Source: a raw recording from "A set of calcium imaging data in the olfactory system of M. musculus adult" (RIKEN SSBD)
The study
In vivo two-photon GCaMP imaging at several levels of the adult mouse olfactory system, comparing activity during nasal airflow (natural breathing, artificial sniffing or continuous flow) and during odors at several dilutions.

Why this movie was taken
It is the blank (no odor, inferred from the file name) trial of a concentration series with butyric acid and 'Hex' (hexanoic acid or hexanal). The mouse is tracheotomized, with artificial sniffing at one cycle per 0.6 s (inferred). GCaMP3, brighter when calcium rises, reports mitral/tufted cells (dendrites in glomeruli, inferred). Both panels show the same 509 x 24 µm strip, 0.66 µm per pixel, enlarged 3x. Top: fluorescence in gray, fixed contrast, lightly smoothed. Bottom: dF/F against the mean of 48-53 s, blurred by 4 µm: black no change, red +30%, yellow +80%, white +150% or more, blue -25%, cyan -50%. The 207 frames are 0.106 s apart, each the mean of 3 scans, covering 48.0-69.8 s of a 73 s recording. No stimulus or breathing trace exists; odor onset in the matching odor trials is inferred at about 55 s. Motion and bleaching are not corrected, so shifts or drift can appear as dF/F changes.

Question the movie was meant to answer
Does fluorescence in this strip change over time during artificial sniffing without odor, and if so where and when?

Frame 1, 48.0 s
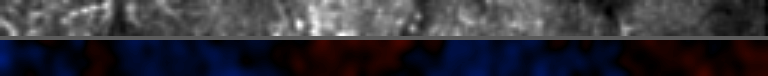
The strip probably crosses several glomeruli of the olfactory bulb, where sensory axons that share one odorant receptor synapse onto mitral and tufted cell dendrites. Receptor input and feedback from local inhibitory interneurons together set dendritic firing and calcium entry, which GCaMP3 reports with a lag of some hundred milliseconds. Olfactory sensory neurons are also known from other work to respond to mechanical pressure, so airflow alone can drive some glomeruli. Because the tracheotomized mouse breathes below the nose, the artificial sniffs, about one per 0.6 s, set the nasal airflow. This blank trial asks what the mitral and tufted cells do with that airflow and no odor.

At this moment the output neurons show only weak departures from their own baseline. The brightly labelled neuropil near the middle, roughly 80 µm across and so about glomerulus-sized, sits modestly above its 48–53 s mean, as does the tissue at one end, while the intervening stretches sit slightly below. Such patches could mean that glomeruli are at different phases of a sniff-locked rhythm, but slow drift or tissue movement could look the same in one frame. The fine bright processes are probably dendrites, and the dark gaps probably vessels or unlabelled cells. Nothing here indicates a strong response.

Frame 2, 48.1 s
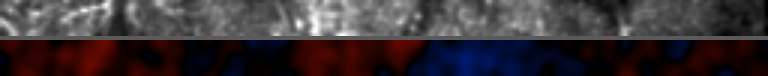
The mitral and tufted cell dendrites at the end of the strip with the fine bright processes may be starting a small calcium rise. Their GCaMP3 signal goes from slightly below baseline to about 6% above it within about 0.1 s. The glomerulus-sized patch near the middle stays raised, while the neighbouring neuropil beyond it stays below baseline, so the change is regional and not a brightening of the whole strip.

If real, it would fit one group of glomeruli receiving airflow-driven receptor input at a different point in the sniff cycle from its neighbours. So small a step within one frame interval is within reach of GCaMP3, so its speed does not rule calcium out. The processes hold nearly the same position, which argues against a large sideways shift but not against a small change in focal depth. One step cannot separate these; a return in the same tissue every 0.6 s or so would favour sniff-locked activity.

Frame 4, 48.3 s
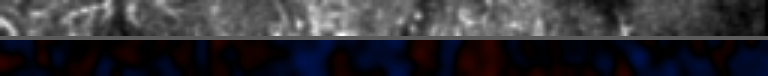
The small rise in the mitral and tufted cell dendrites has already ended. It spread weakly into the adjoining neuropil by 48.2 s, then was back around baseline by 48.3 s. Over the same interval the glomerulus-sized patch near the middle went from about 6% above its mean to slightly below it, while part of the neuropil beyond swung the other way, from below to slightly above.

A brief calcium transient remains possible. At body temperature calcium leaves GCaMP3 with a half-time of about 0.13 s (PMC4630588), and the fall here is only about 5% of the mean signal, so the indicator could follow it if calcium is cleared quickly. Slight movement of the bulb through focus, from heartbeat or breathing, or simple noise could look the same. The processes keep their positions, so any movement would be mostly in depth. The middle patch fell before the end dendrites did, which a change common to the whole strip would not explain. A repeat at the sniff interval would support sniff-locked activity.

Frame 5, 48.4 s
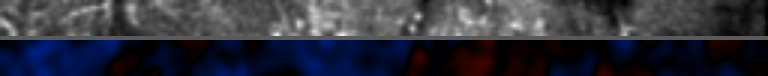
The mitral and tufted cell dendrites at the end with the fine processes now sit about 7% below their own mean, after being modestly above it at 48.1 s and near it at 48.3 s. The glomerulus-sized patch near the middle stays low, and the dip now covers more of it, while the neuropil just beyond keeps a weak, patchy rise.

These two regions have therefore fallen within about 0.3 s while a third has not, so general dimming is unlikely. This could be the falling half of a sniff-locked rhythm, with calcium being cleared between airflow pulses and the third glomerular region out of phase; a fall spread over 0.3 s is one GCaMP3 can follow. Movement in depth is the alternative, since a tilt could dim one region and spare another, and the processes keep their places sideways. If sniffing drives it, the dendrites should rise again near 48.7 s.

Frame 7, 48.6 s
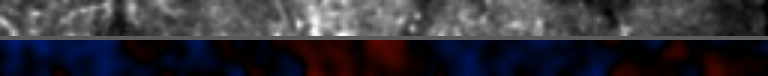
The glomerulus-sized patch near the middle has swung back up: its mitral and tufted dendrites go from below their mean at 48.4 s, through a smaller dip at 48.5 s, to about 5% above it now. The patch was last raised at 48.0-48.1 s, so the 0.5-0.6 s interval roughly matches one artificial sniff. That is the first hint of sniff-locked calcium entry here, but it is a single weak cycle.

The neuropil just beyond it moves oppositely again, falling from slightly above to slightly below its mean. The dendrites at the end with the fine processes dip further at 48.5 s, then partly recover without yet passing baseline, so they turn about one frame later than the middle patch. Glomeruli driven at different sniff phases would produce this pattern, and changes of this size and pace are within what GCaMP3 can follow. A rhythmic tilt of the bulb through focus, perhaps with the mouse's own breathing, could also do it. Further cycles are needed to tell.

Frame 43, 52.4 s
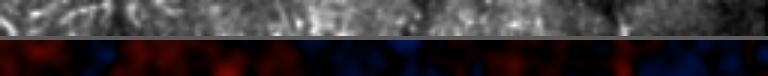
The mitral and tufted cells have kept up a regular rhythm through almost four seconds of sniffing without odor. The dendrites at the fine-process end peak at 48.7, 49.4, 49.9, 50.5, 51.2, 51.8 and 52.3 s, about 0.60 s apart and so once per artificial sniff. Their swings reach about 8% either side of the middle level, while the average over each cycle stays within about 4% of baseline, so no lasting calcium rise has built up.

Each territory keeps its own place in the cycle. The middle patch peaks about 0.06 s before the end dendrites, and the neuropil beyond it about 0.2 s after them, which makes it nearly opposite to the patch. Noise would not hold such timing.

Sniff-paced receptor input reaching glomeruli at different phases fits this well. In other mice, mitral and tufted cell fluorescence also follows respiration in clean air (PMC3610170). The swings are slow enough for GCaMP3, whose calcium release has a half-time near 0.13 s at body temperature, and the processes hardly move sideways. A sniff-locked change in focal depth is still possible.

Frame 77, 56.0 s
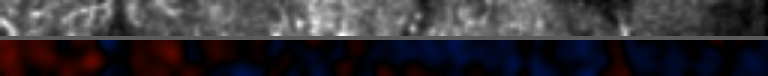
The mitral and tufted cells keep the sniff-paced rhythm, now on top of a slow, shallow sag at the fine-process end. From about 52.7 to 55 s the dendrites there average 3-6% below their baseline, with troughs of 10-12% and peaks that often barely reach the mean, and they climb back toward it by 56.0 s. Other territories change their average by less than 3%. There is no rise about a second after odor would probably have arrived in the matching trials, so nothing here suggests that this blank evokes a response.

The rhythm itself is unchanged. The end dendrites are above their mean at 55.4 s, lowest at 55.6-55.7 s and above it again by 55.9 s. The middle patch leads them, on average by 0.06-0.07 s, and the neuropil beyond lags by about 0.2 s, as it did earlier.

Timing that stays fixed from territory to territory fits glomeruli driven at their own sniff phases. The sag could be a small fall in tonic calcium or slow drift in depth.

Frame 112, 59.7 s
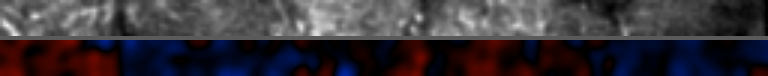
The mitral and tufted cell dendrites at the fine-process end have risen to a higher level, the first change in this trial that clearly outlasts a single sniff cycle. The climb starts near 57.1 s, and from about 57.6 s the signal averages 11-14% above baseline. Sniff-paced peaks reach 22-24% at 57.7, 58.4 and 59.0 s, and the troughs stay at or just above the mean. The middle patch joins about half a second later, averaging about 6% up. The neuropil between these two and the far end sink by about 3%, and the neuropil beyond the middle patch stays near its mean.

The rise stops at the dark gap bordering the end dendrites, inside which fine processes and diffuse neuropil brighten together. Stronger tonic drive to two glomerular territories, with slight suppression of others, would fit this without any odor. Slow drift in depth could also raise some regions and lower others. The tissue does slip sideways by roughly 1 µm at 59.7 s, but only for that moment, so it does not explain the preceding 2.5 s.

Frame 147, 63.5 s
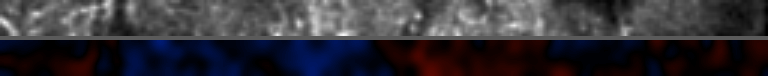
The mitral and tufted cell dendrites at the fine-process end stay raised on average, although less than before. Averaged over each sniff cycle they come down from about 11% above baseline near 60 s to 4-5% by 62.5 s, then return to 11% at 63.1 s. Their troughs now dip slightly below the mean, to about 6% below it at 62.8 s, so deeper troughs accompany a weaker but continuing elevation. The swing at 63.1 s averages about 21% and exceeds 30% only in its brightest spots.

This swing builds over about 0.3 s and fades over about 0.4 s, and the processes brighten in place without measurable sideways movement. A stronger sniff-paced input on a slowly changing tonic level would fit; a change in depth is not excluded.

The neuropil beyond the middle patch has drifted up, averaging 4-6% above its mean from 62.4 s and staying above it through the latest cycle. The middle patch has returned to its baseline average and still swings both ways. Elevation is thus moving between territories, through weak tonic activity or slow drift.

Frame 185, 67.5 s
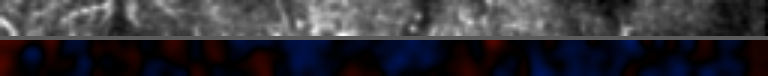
The mitral and tufted cells have let the slow elevations go, one territory after another. The dendrites at the fine-process end peak once more at about 19% at 63.7 s, return to baseline by 64.5 s, dip to an average of about 5% below it around 65.5 s and then settle slightly above it. The neuropil beyond the middle patch stays raised by 4-7% until about 65.4 s, then drops to about 3% below its mean. The middle patch and the far end are also raised by a few per cent, mainly around 64-65.5 s, so a different set of territories is up than at 58-60 s. Shifting tonic activity or slow drift in depth could each produce this.

The sniff rhythm continues underneath. The end dendrites go from below their mean at 67.0 s to about 12% above it at 67.3 s and back near it by 67.5 s, a smaller peak than the 21% at 63.1 s. The middle patch again leads them slightly and the neuropil across the dark gap follows almost together, as sniff-driven input shared by several glomeruli would predict.

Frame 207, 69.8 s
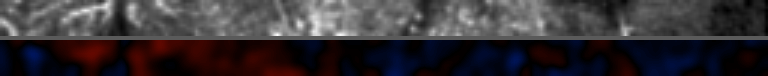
The mitral and tufted cells finish the trial with the same sniff-paced fluctuation and no lasting calcium response, about 15 s after odor would probably have arrived in the matching trials. The fine-process dendrites are above their mean at 69.1-69.2 s, lowest near 69.4 s and clearly raised again by 69.6-69.7 s. Peaks since 67.5 s stay near 6-11%, and the average level is within about 3% of baseline.

The timing between territories has also held. The middle patch still leads the end dendrites by about 0.05 s, the neuropil across the gap follows them by a few hundredths of a second, and the neuropil beyond the middle patch peaks about 0.2 s after them. That last region now swings around a level about 4% below its mean, which hides its nearly opposite phase.

A sniff-paced airflow input reaching neighbouring glomeruli at different times fits this order best. A rigid tilt should give regions moving together or exactly opposite, not several intermediate delays, and the processes barely shift sideways. Movement in depth cannot be excluded without a breathing trace.

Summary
Olfactory sensory axons excite mitral and tufted cell dendrites within glomeruli, and local interneurons restrain them. In other work some receptor neurons respond to airflow, and mitral and tufted cell signals follow respiration in clean air (PMC3610170). Here every territory in the strip fluctuated throughout with a period of 0.60 s, the inferred sniff interval. The fine-process dendrites show 37 peaks, with swings of about 8% either side of their running level; the middle patch swings by about 6% and the others by 2-4%. Each territory keeps its own phase. Relative to the fine-process dendrites, the far end peaks about 0.12 s earlier, the middle patch 0.06 s earlier, the neuropil across the gap 0.02 s later and the neuropil beyond the middle patch 0.2 s later. The phase changes abruptly at territory borders, most sharply at the dark gap beyond the middle patch.

A slower change lay beneath this rhythm. The fine-process dendrites sagged by 3-6% from about 52.7 to 55 s, then stayed raised from about 57.1 to 64.2 s. They averaged 11-14% above baseline from 57.6 to 60.5 s, less at 61-62.8 s and about 11% again near 63 s. The middle patch rose about 6% at 57.6-60 s, while the neuropil across the gap and the far end fell about 3%. The neuropil beyond was raised by 4-7% at 62.5-65.4 s. All returned close to baseline.

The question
Yes. Fluorescence changes without odor, in two ways. A sniff-interval rhythm is present everywhere and from the first second, strongest in the fine-process dendrites and the middle patch. A slow, temporary elevation runs from about 57 to 64 s at the fine-process end, with smaller changes elsewhere. There is no step at the inferred odor time and nothing like the odor trials, in which the neuropil beyond the middle patch rises by about 130% from 55 s.

The rhythm is most likely sniff-driven calcium entry. Its period matches the sniff; the four odor trials examined show the same rhythm before odor, with closely similar delays for most territories; and two of its sharp borders match those of an odor-responsive territory. Fine structures and diffuse neuropil scale together, and sideways movement at the sniff period is about 0.1 µm or less. GCaMP3, with a calcium-release half-time near 0.13 s at 37 °C (PMC4630588), can follow it, as it follows sniffs during odor. Movement in depth was not measured, and no sniff trace exists, so this is strong but not conclusive. The slow change is less certain.

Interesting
1. The fine-process dendrites were raised for about 7 s, starting roughly 2 s after the inferred odor time. Spontaneous or state-dependent activity, valve switching or depth drift could cause this. Residual odor is less likely, because the neuropil beyond the middle patch, which answered all four odor trials most strongly or nearly so, did not rise with it. The same dendrites also wander by several per cent before odor in other trials. Confidence is high that fluorescence rose, low to moderate that calcium did. Repeated blanks with and without valve switching, imaged alongside a calcium-insensitive red marker, would test it.

2. Neighbouring territories hold different sniff phases, spanning about 0.3 s, with nearly flat timing within each one. Receptor-specific airflow sensitivity, or different delays through local inhibition, could set this. A rigid tilt would give only in-step or opposite swings. Confidence is high in the order, moderate in its neural origin. Changing the sniff rate while recording airflow and chest movement would test it: neural delays should depend on the sniff, and movement on the chest.

3. The rhythm was modestly larger during the slow rise, about 10% either side at 57-60.6 s against about 7% just before. Network excitability could scale sniff input, or drift could place the dendrites where focus matters more. Confidence is low to moderate. Stopping the airflow should abolish an airflow-driven rhythm, and blocking glutamate receptors in the bulb should weaken a synaptic one while sparing movement.

